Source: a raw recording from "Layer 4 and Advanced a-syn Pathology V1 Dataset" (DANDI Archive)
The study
Alpha-synuclein preformed fibrils, which seed Lewy-like aggregates, were injected into mouse primary visual cortex (V1). Neuronal calcium was then imaged in vivo, in layer 4 at 3-6 months and in another mouse line at an advanced stage of pathology.

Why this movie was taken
It is one of many runs collected to follow V1 activity after injection. It shows live Scnn1a-Cre:GCaMP8s mouse 1151 at 3 months; the file does not say whether it received fibrils or was a control. The run is labelled DG, read as drifting gratings; stimulus times are not stored. Two-photon imaging of GCaMP8s, mainly in layer 4 excitatory neurons; it brightens when they fire and does not label aggregates. Left: fluorescence, fixed contrast. Right: same field, dF/F above each pixel's 30th percentile in this clip, black 0% to white +86%; fine speckle is noise and embossed edges are tissue motion. Imaged at 10 Hz, 4 raw frames averaged per movie frame (0.4 s); 150 frames, 0-59.6 s, excerpted from mid-run (raw frames 783-1382 of 1500). Averaging blurs fast events. Frames rigidly aligned and smoothed; bleaching not corrected. Spatial scale not recorded; orientation may be rotated or mirrored. Not chosen for its content, so it may be uneventful.

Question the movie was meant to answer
Which cells in this V1 field, if any, change in calcium signal during the visual stimulation run, when, and how are they distributed in space and time?

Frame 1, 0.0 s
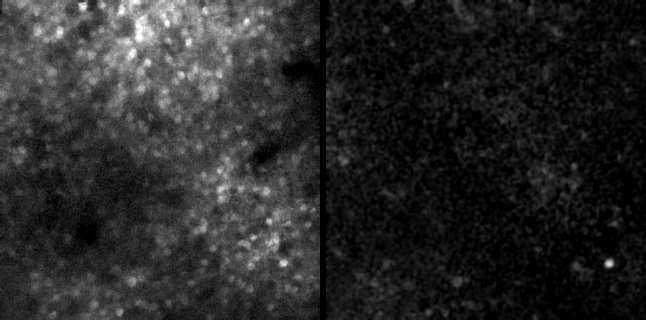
Layer 4 of primary visual cortex is where input from the visual thalamus arrives most densely. Its excitatory neurons, here mostly carrying GCaMP8s, combine that input with local recurrent excitation and inhibition, and in healthy mouse V1 many fire selectively for a grating's orientation or direction. Spikes open voltage-gated calcium channels, calcium binds the sensor, and the soma brightens, then fades over some hundreds of milliseconds or more as calcium is cleared. The run asks which neurons gratings recruit, and across the study whether synuclein seeding alters that; this mouse's treatment is unknown and aggregates are unlabelled.

The small bright spots are densely packed somata amid a haze of neurites and out-of-focus cells. Dark gaps without sensor are probably blood vessels or their shadows, and the uneven brightness between regions may reflect expression, depth or optical access as much as activity.

At this moment the population is mostly near its baseline. One soma stands out, far above its own resting level, so it has probably just fired a burst; the clip starts mid-run, so its onset is unseen. A faint, diffuse rise in the neighbouring tissue could be weak neuropil activity, but one frame cannot establish that or tie either signal to a grating.

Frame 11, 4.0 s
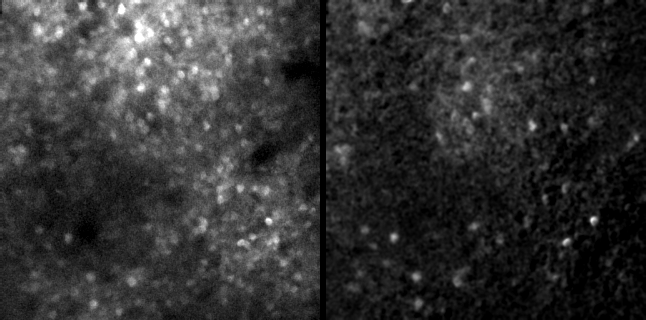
Firing in the layer 4 population is sparse and quickly changes hands until a locally shared response appears. The soma active at the start loses about half its signal in the first second or so and is nearly spent by 2 s. A different neuron far from it peaks at 1.2 s and is back near baseline only by about 3.6 s, the brief rise and slower fall of a spike burst read through GCaMP8s, perhaps with some later spikes. Another soma stays moderately elevated from 0.8 to 3.2 s, and a small left-edge group glows over much of the same period, so these cells probably fired repeatedly.

Between 3.2 and 4.0 s, several somata in one densely labelled region brighten together with the neuropil around them, and scattered cells elsewhere also rise. The diffuse part probably reflects calcium in the labelled cells' dendrites and local axons, plus out-of-focus somata, as a neighbourhood receives common thalamic or recurrent drive. A grating or an arousal change could cause this. Slight tissue motion shades edges now, especially near the lower right, but does not easily explain a patch of broad brightening.

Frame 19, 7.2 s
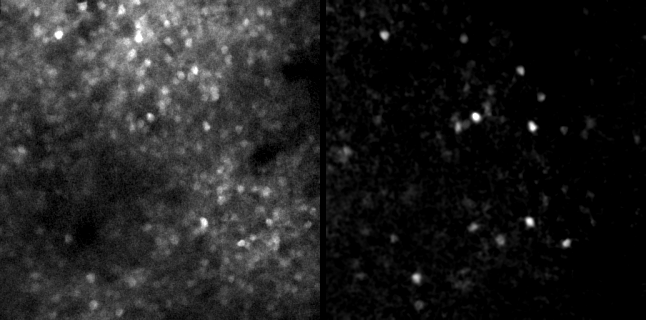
The locally shared response gives way to sustained firing by a sparse, scattered set of neurons. The neuropil glow around the first patch fades from 4.4 s, while one soma within it climbs by 5.2 s and stays near the top of the range through 7.2 s. A neighbour outside the patch is active throughout and strengthens. GCaMP8s decays too quickly for one burst to explain such plateaus, so these cells probably keep spiking, as matched neurons can during a grating.

Membership also turns over. Two cells bright at 4.0-4.8 s fade, another far away switches on by 5.2 s, and two more join by 6.8 s. Active cells sit among quiet ones, consistent with the intermixed orientation preferences of mouse V1, though tuning cannot be tested here.

Neuropil rises again at 5.6 s and 6.4 s, to about 15% above baseline. That matches the level at 4.0 s but is spread more evenly across the field, so shared drive probably returned briefly. By 7.2 s the background drops widely, most on the right side, while active somata remain bright. Fading common drive or inhibition could do this, but so could a small focus shift.

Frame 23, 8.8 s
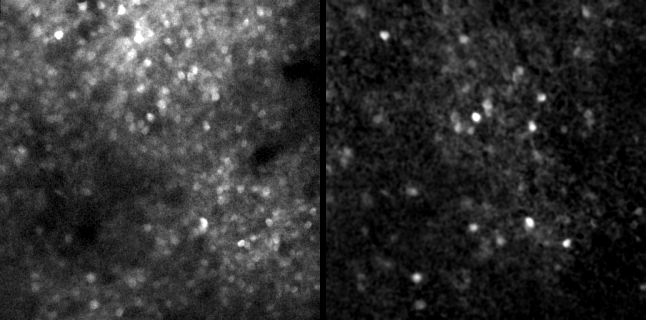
The same sparse ensemble keeps firing until a broad rise joins it at the end. From 7.2 to 8.4 s the background stays low while several widely separated somata hold their plateaus, including the brightest cell of the first patch, so these neurons probably keep spiking without much change in the tissue around them. Their drive is not uniform: one upper soma fades gradually, and another cell, in the dim region on the left, appears by 8.4 s.

At 8.8 s the neuropil brightens across much of the field within one 0.4 s step, least at the lower right. A soma that had been weakly active strengthens sharply, as do cells beside the patch's brightest neuron. The fading upper soma gains a neighbour on one side, probably an adjacent neuron or process switching on, since other somata stay crisp. A new volley of shared thalamic or recurrent input, or an arousal shift, could do all this. A small change of focus could still add to the diffuse part, so the selective somatic rises are the stronger evidence of firing.

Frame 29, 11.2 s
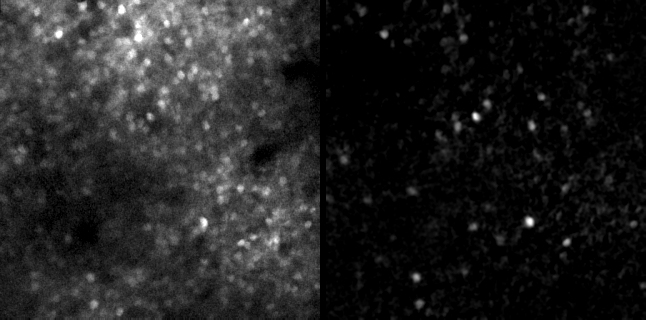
The layer 4 population passes through a shared volley lasting about two seconds, then disengages. From 9.2 to 10.0 s the neuropil stays raised while the patch's brightest neuron is joined by strengthening neighbours, and separate cells near both side edges rise too. This persistence, with selective recruitment of somata, makes common thalamic or recurrent drive more likely than a momentary focus shift for the rise that began at 8.8 s.

The neurons leave at different times. The far lower-right cell weakens from about 10.0 s and the patch neighbours from 10.4 s, whereas one near the bottom strengthens until 10.4-10.8 s. The brightest patch cell and another below it outlast most, so they probably receive stronger or longer drive.

At 11.2 s the neuropil and most somata dim together, the neuropil most in the upper and left regions. Waning input or inhibition may contribute, but so wide a drop in 0.4 s could include a focus change; stimulus offset cannot be tested.

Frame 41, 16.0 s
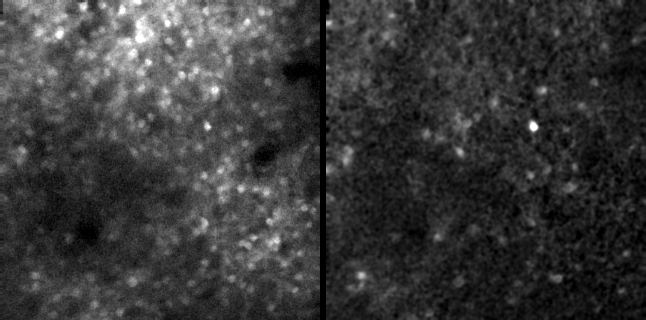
The earlier ensemble falls silent, and a different set of layer 4 neurons begins to take over. As the neuropil reaches its low point at 12.0 s, the brightest cell of the first patch is already down to about half its peak and is faint by 14.4 s. The cell below the patch stays near its peak until 12.4 s, then declines over about three seconds and is faint only by 15.6 s. That decline takes longer than GCaMP8s usually needs after one burst, so their firing probably tapered off as drive waned or adaptation built up. An upper-left cell and a couple of lower-right cells respond briefly around 13.2-14.0 s, but few somata stand out at 14.4 s, an apparent lull.

One neuron to the right of the patch, intermittently active before, strengthens at 15.2 s and reaches the top of the range by 16.0 s, probably a strong new burst. Cells near the left edge, at lower left and in the patch also rise, with neuropil brightening most at upper left, suggesting renewed shared drive to a partly different membership.

The background rebound at 12.8 s carries embossed edges, so it, and perhaps the preceding dimming, owes something to tissue motion.

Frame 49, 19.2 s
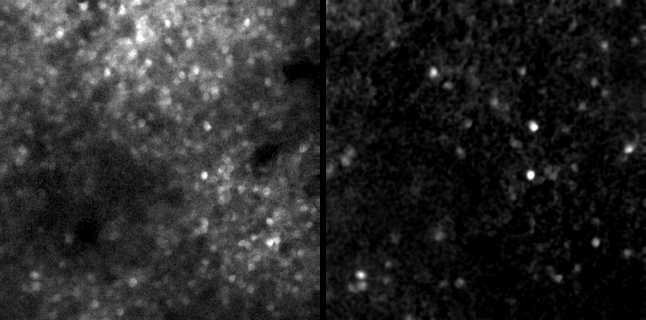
The new ensemble assembles one neuron at a time while shared activity stays high, then keeps firing as the surrounding tissue goes quiet. The cell right of the first patch stays near the top of the range from 16.0 to 19.2 s, so what I called a burst is better read as sustained or repeated firing. By 17.2 s the neuron just below it, previously faint, and a lower-right cell have joined; an upper cell follows at 17.6 s and one near the right edge at 18.8 s. The patch cells fade meanwhile.

These staggered onsets suggest that individual tuning, receptive-field position or thresholds shape recruitment. Durations differ too: the lower-right cell has lost about half its signal by 19.2 s, whereas the lower-left cell dims and then brightens again, probably a second bout of spikes.

Neuropil is raised throughout, reaching about 20% above baseline at 16.4 s and again at 17.6-18.0 s, then falls to about 7% at 19.2 s. Shared drive may be waning, though a focus shift could contribute; the persistent somata indicate selective firing.

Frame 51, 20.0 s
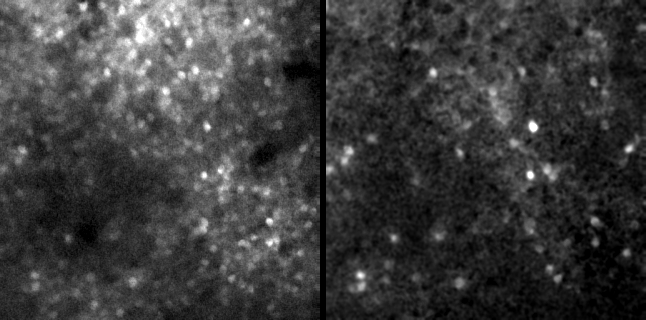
Shared activity returns to the layer 4 neuropil while the ongoing ensemble keeps firing. The background climbs in two steps, at 19.6 and 20.0 s, mostly across the upper and central tissue and much less at the lower right. The drop at 19.2 s was therefore a brief dip, not the start of lasting disengagement.

The two brightest central neurons hold near the top of the range throughout, so they probably continue spiking. The upper cell and the right-edge cell stay active but gain little as the background rises, while the cells near the left edge, a small cluster beside the lower central neuron and a soma beside the dark gap at lower left strengthen. So uneven a gain argues against a uniform brightness artefact and suggests renewed thalamic or recurrent drive reaching a changing membership.

The neuropil is brightest in a patch up and left of the central pair, perhaps local dendrites and axons or out-of-focus somata. Slight focus movement may inflate the broad rise.

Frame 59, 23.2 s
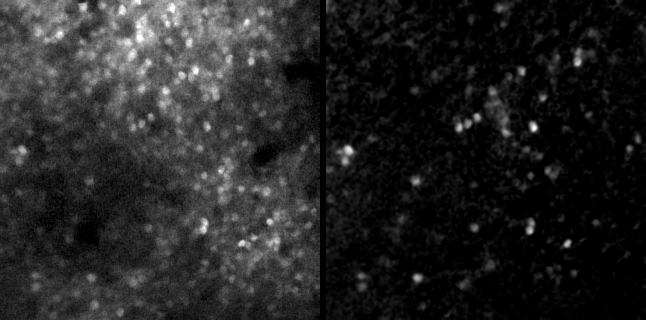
The layer 4 ensemble passes through another shared volley as its membership turns over. The lower central neuron fades steadily from 20.4 s, and the lower-left pair also weakens, so their spiking probably tapers off. The upper central neuron outlasts them, weakening only near the end. Meanwhile, a close pair below the central neurons rises at 20.4 s and is strong from 21.2 to 22.0 s.

The elongated neuropil patch up and left of the central pair climbs to a peak at 21.6-22.0 s, with somata at both its ends and three neighbouring neurons beside it. This tight grouping suggests local shared thalamic or recurrent drive, though one event cannot show that these cells share tuning or connections. An upper-right pair strengthens later, by 22.0-22.8 s.

At 23.2 s the neuropil collapses across the field, but many of these somata remain above baseline. Shared drive may have ended while calcium clears or some cells keep firing; so abrupt a loss of haze, with upper somata looking crisper, could also include a focus shift.

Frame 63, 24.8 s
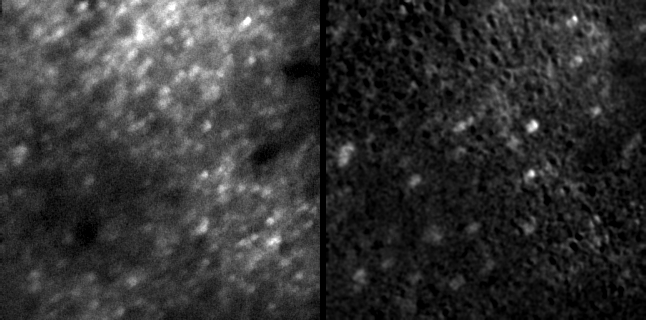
The last volley's ensemble disperses in stages, while two central neurons resume strong firing and the tissue then begins to move. The lower-right cell and the close pair below the central neurons weaken by 24.0 s, as expected if their spiking stops and calcium clears. The lower-left soma outlasts them, still strong at 24.0 s and then losing half its signal in one step. The upper central neuron brightens again instead, and the lower one, faint at 23.6 s, jumps by 24.0 s. Both remain bright through 24.8 s, so they probably fired new bursts rather than slowly clearing old calcium.

The elongated patch persists to 24.0 s, with a faint chain continuing from it toward the lower central neuron. This could be a labelled process or several aligned somata.

From 24.4 s, somata smear along one diagonal and edges emboss, so the mouse is probably moving. Locomotion or arousal often raises mouse V1 activity, but here the smear confounds the diffuse rise, the fading of the three patch neighbours and the new upper-right spot at 24.8 s.

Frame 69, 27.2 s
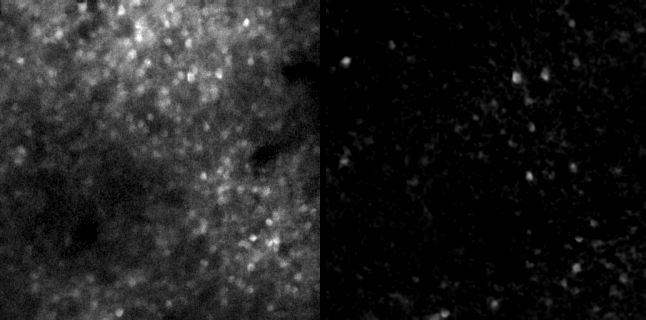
The layer 4 ensemble turns over again: the central pair's firing wanes and new groups take over, first at lower right and then in the upper tissue. Once the smear clears at 25.2 s, both central neurons and the upper-right cell are still bright through 25.6 s, so the upper-right spot I treated as confounded by motion was probably real activity. The upper central and upper-right cells then fade over about a second, along with the left-edge cells, as expected when spiking declines and calcium clears. The lower central neuron dims by 26.4 s but recovers at 26.8 s, probably with another bout of spikes.

Recruitment is staggered. Lower-right cells are active from 25.2 to 26.8 s, and by 26.0 s neuropil is highest around them, suggesting local drive. A soma above the central pair rises at 26.4 s, then a pair farther up and a separate upper-left cell at 26.8 s. Both pair members and the upper-left cell stay bright at 27.2 s as the neuropil collapses across the field. This suggests selective drive amid weak background input, although dark shading beside the pair leaves some contribution from a focus shift possible.

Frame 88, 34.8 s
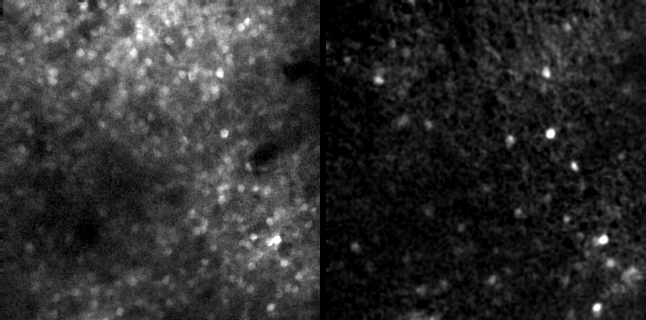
The layer 4 population falls into its longest lull so far, then a largely new group fires as shared drive returns. The upper pair is fading by 28.4 s, the upper-left cell lingers to 28.8 s, and from 29.6 to 32.4 s only a few faint somata show. Fluorescence across the field drops below its usual baseline by 32.0 s, so very weak firing may be hidden. Reduced thalamic drive, a blank between gratings or a quieter brain state could explain this, but stimulus times are missing.

A small rise at 30.4 s briefly interrupts the lull. The upper-left cell flickers, a second upper-left soma appears, and the pair's right-hand neuron, lost by 29.6 s, returns. That neuron strengthens from 32.4 s and keeps climbing, so it probably led the network. Neuropil rises broadly at 33.2 s, with the second upper-left cell and a lower-right cell.

By 34.8 s a central-right neuron and one below it have jumped from weak to strong signals, along with two lower-right cells, probably new bursts. The pair's left member stays quiet, so recruitment is selective. Streaked texture in the upper tissue suggests movement may inflate the diffuse rise there.

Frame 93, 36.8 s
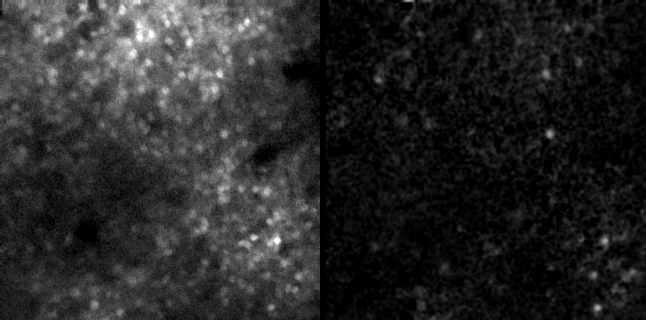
The volley ends and the layer 4 ensemble runs down, each neuron at its own pace. At 35.2 s the streaking has cleared, yet the upper neuropil stays raised, notably around the returned upper-pair neuron, so movement probably did not create all of the earlier diffuse rise. That haze drains by 36.0 s, suggesting that shared drive has waned.

The cell below the central-right neuron loses most of its signal within about 0.8 s, as expected of calcium clearing after a short burst. The central-right neuron, the upper-pair neuron and the bottom lower-right cell dim gradually and remain visible at 36.8 s. They probably added some spikes, although the brightest began at the display ceiling, so a larger initial calcium load could also prolong their fading.

A small soma beneath the upper-pair neuron appears faintly at 36.0-36.4 s, perhaps weak late firing. At 36.8 s the background recovers slightly and one silent lower-right soma begins to rise, so a new volley may be starting, but strong recruitment is not yet evident.

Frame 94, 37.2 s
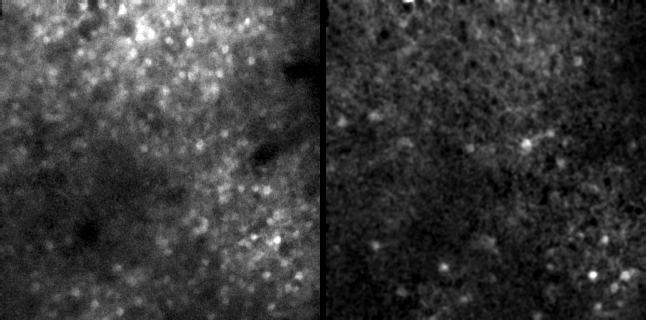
A new volley begins, recruiting a different set of layer 4 neurons as the last one finishes fading. Neuropil rises by about a tenth within 0.4 s, mostly in the upper tissue, leaving small dark spots that may be quiet somata among active dendrites and axons. The faint recovery at 36.8 s was probably its leading edge.

A soma beside the central-right neuron jumps from near baseline to strong signal, while that neuron and the upper-pair neuron fade against the brightening background. In the lower-right group, one cell that had just begun to rise comes near the top of the range and a neighbour strengthens, but the bottom cell dims. A lower-left cell and two near the left edge also rise. These opposite changes among nearby cells suggest selective new spiking on top of shared thalamic or recurrent drive.

So rapid an exchange could include a focus shift, particularly in the upper-pair neuron's abrupt loss. A faint strand joins the new soma to the central-right neuron, perhaps a dendrite, but it does not demonstrate a connection.

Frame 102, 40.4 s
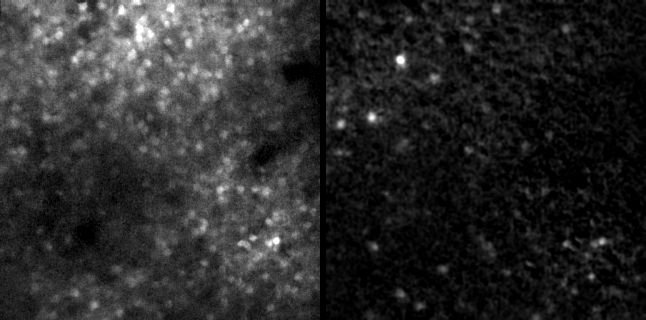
The volley peaks and drains over about three seconds, while layer 4 firing passes from the centre and lower right to a small group on the left. Neuropil is highest at 38.0 s, about a quarter above baseline, then falls unevenly, with a partial rebound at 39.6 s. Shared thalamic or recurrent drive therefore probably wanes in pulses; a brief focus shift alone would not readily explain this.

The new central soma peaks at 37.6 s and has lost most of its excess by 39.2 s, fitting a short burst followed by calcium clearance. The lower-right cell stays near the display ceiling until 38.8 s, so it probably kept spiking before fading. Beside it, a close pair flares at 39.2 s and weakens by 40.0 s.

Three left-edge neurons are strong by 38.4 s, and two persist. An upper-left neuron switches on at 37.6 s, dips around 39.2 s, then reaches the ceiling at 40.0-40.4 s as the background darkens, probably a second, stronger bout driven by selective input.

The strand beside the central soma is almost gone by 37.6 s. So short a signal could be brief dendritic calcium or chance neuropil texture.

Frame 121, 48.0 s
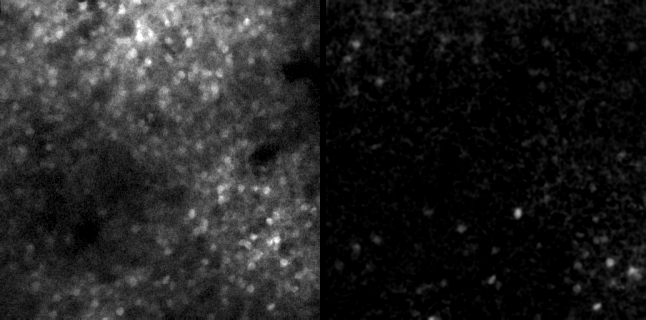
The layer 4 network enters its longest stretch without a field-wide volley, yet individual neurons keep firing. Neuropil is almost dark at 41.6 s and recovers only weakly, mostly at lower right, so shared thalamic or recurrent drive is probably low while selective input or local excitation still brings some cells to threshold. A blank screen or a quieter brain state would fit, but neither can be tested.

The upper-left neuron stays near the display ceiling through 42.8 s, then declines over several seconds and is lost by 48.0 s. That is too slow for calcium clearance after one burst, so its spiking probably tapered off; the left neighbour fades sooner.

By 42.8 s, activity has spread to a neuron on the right, a lower central pair and a lower-right cell. A soma to the right of the pair appears by 45.6 s and remains strong at 48.0 s as the pair fades, while the lower-right group changes membership. Grainy haze there may partly reflect a focus shift.

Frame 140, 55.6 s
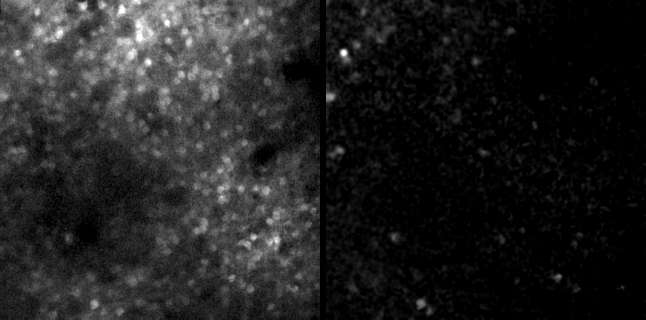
Layer 4 firing moves from the lower right to the left side, carried by two shared rises that end the quiet stretch. The first, at 49.2-50.0 s, lifts neuropil across the field by about a tenth, most at upper left. A lower-right soma fires strongly as it starts and several upper neurons brighten, so common drive probably reached many cells. The lower-right group and the soma beside the central pair then sink near baseline by 50.8 s, probably because their spiking stopped and calcium cleared. Haze lingers at upper left to 52.4 s, where local drive probably helps recruit a top-left neuron that nears the display ceiling at 50.8 s.

Two adjacent upper-left neurons appear to trade places: one is strongest at 49.6-50.4 s, the other rises from 52.0 s and is strong again at 54.0 and 55.6 s. A left-edge neuron and a bottom-left neuron are strong by 52.0 s and stay bright as the neuropil nearly vanishes at 52.8-53.2 s. Outlasting that loss suggests continued spiking on selective input, although the abrupt darkening could include a focus shift.

The second shared rise, at 53.6-54.0 s, again spans the field, and another left-edge cell and a lower-right cell join by 54.4 s. It is gone at 54.8 s, when the bottom-left neuron also weakens.

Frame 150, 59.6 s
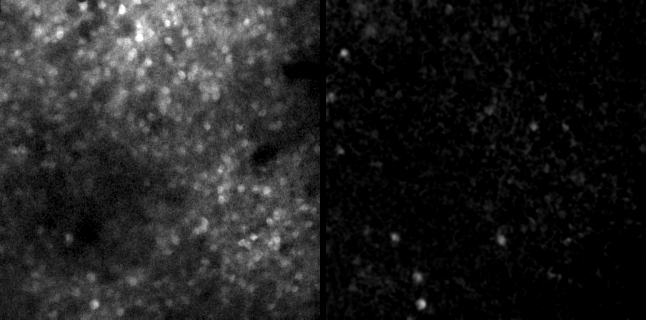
The layer 4 population passes through one more shared rise, a weak one of about a second, and the clip ends with firing again confined to scattered neurons. The upper-left neuron dims from 56.0 to 57.2 s, brightens again with the shared rise and is weaker from 58.8 s, too slow for a single burst, so its spiking probably continued in bouts. A lower central neuron is already active at 56.4-56.8 s, ahead of the broader rise.

Neuropil brightens widely at 57.6 s by about 8%, extends across the right side by 58.4 s, and is gone at 58.8 s. A small group of right-central neurons appears with it, including the upper central neuron that dominated earlier volleys; two stay visible through the collapse, then dim by 59.2 s. Their persistence suggests selective spiking during brief shared drive, though a focus shift may sharpen the haze's loss.

The bottom-left neuron weakens further, then brightens strongly by 59.6 s along with a cell just above it, probably a new bout. Without stimulus times, none of these responses can be assigned to a grating, nor to synuclein pathology.

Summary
Layer 4 excitatory neurons combine thalamic and local recurrent input. GCaMP8s reports their spike-driven calcium, while the haze pools neurites and out-of-focus somata. Activity alternated between broad rises in neuropil and sparse, changing sets of active somata. Clear shared rises came at about 4.0, 6.4, 8.8-10.8, 16.0-22.8 (with a dip at 19.2), 33.2-35.2 and 37.2-39.6 s, the largest reaching about a quarter above baseline at 22.0 and 38.0 s. Smaller ones followed at 49.2-50.0, 53.6-54.0 and 57.6-58.4 s. Each recruited only some neurons, which probably received stronger or better-matched drive.

Many somata outlasted the haze. The cell below the first patch stayed bright past 12.0 s, a central neuron was strong for most of 16-25.6 s, and an upper-left neuron declined slowly after 42.8 s. Continued spiking explains such durations better than slow clearance of one burst. Lulls came around 14.4 s and 29.6-32.4 s. From 40.8 to 48.0 s field-wide activity stayed weak, yet single cells kept firing. Tissue motion was plainest at 24.4-24.8 s. Elsewhere, broad brightness did not follow sideways movement, although axial shifts remain possible.

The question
The movie answers it partly. It shows which cells change and when: roughly a hundred sites over the minute, up to about thirty at once near 22 s, scattered among many that stay near baseline, with staggered onsets and changing membership. The frame at 0.0 s shows one strong cell, 11.2 s a scattered ensemble against dark neuropil, 37.2 s selective somata within a broad rise, and 59.6 s a few lower-left and other cells. At 24.8 s, smear and embossing make only the strongest somata trustworthy. The movie cannot tie a response to a particular grating, measure tuning or reveal an effect of synuclein: stimulus times, treatment and aggregate labels are missing. Rapid events and weak responses may also be missed.

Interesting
1. New recruitment comes in a beat of about 4 s. Onsets bunch near 17.4, 21.4, 25.0, 30.2, 34.2, 37.8, 41.8, 45.4, 49.4, 53.8 and 57.4 s. Another grating run from this mouse and one from another mouse also pace near 4 s, a third mouse's grating run paces nearer 6 s, and two spontaneous runs have no reliable beat. Grating presentations probably help time the volleys. I am moderately sure of the beat and less sure of its cause, because the clips are short and trial times are missing. Aligning the whole run to the stimulus log would settle it.

2. Somata often stay active after neuropil collapses, as at 11.2-12.0 and 41.6-42.8 s. Selective input or recurrent excitation may sustain firing when shared drive wanes. I am moderately sure of the persistence and unsure of the cause, because focus shifts could remove haze. Neuropil-subtracted traces with a structural marker for axial motion would help; imaging thalamic axons would test the input.

3. Gratings cannot be the only source of the broad rises, since a spontaneous run in this mouse swings by a similar amount without the beat. In layer 2/3 of mouse V1, neuropil both follows gratings and carries fluctuations shared over at least 200 micrometres that depend on brain state (PMC5519560). Arousal or locomotion could therefore add to, or modulate, the stimulus drive here. My confidence is low. Pupil and running records, blank-screen trials and a calcium-insensitive fluorophore could separate these.

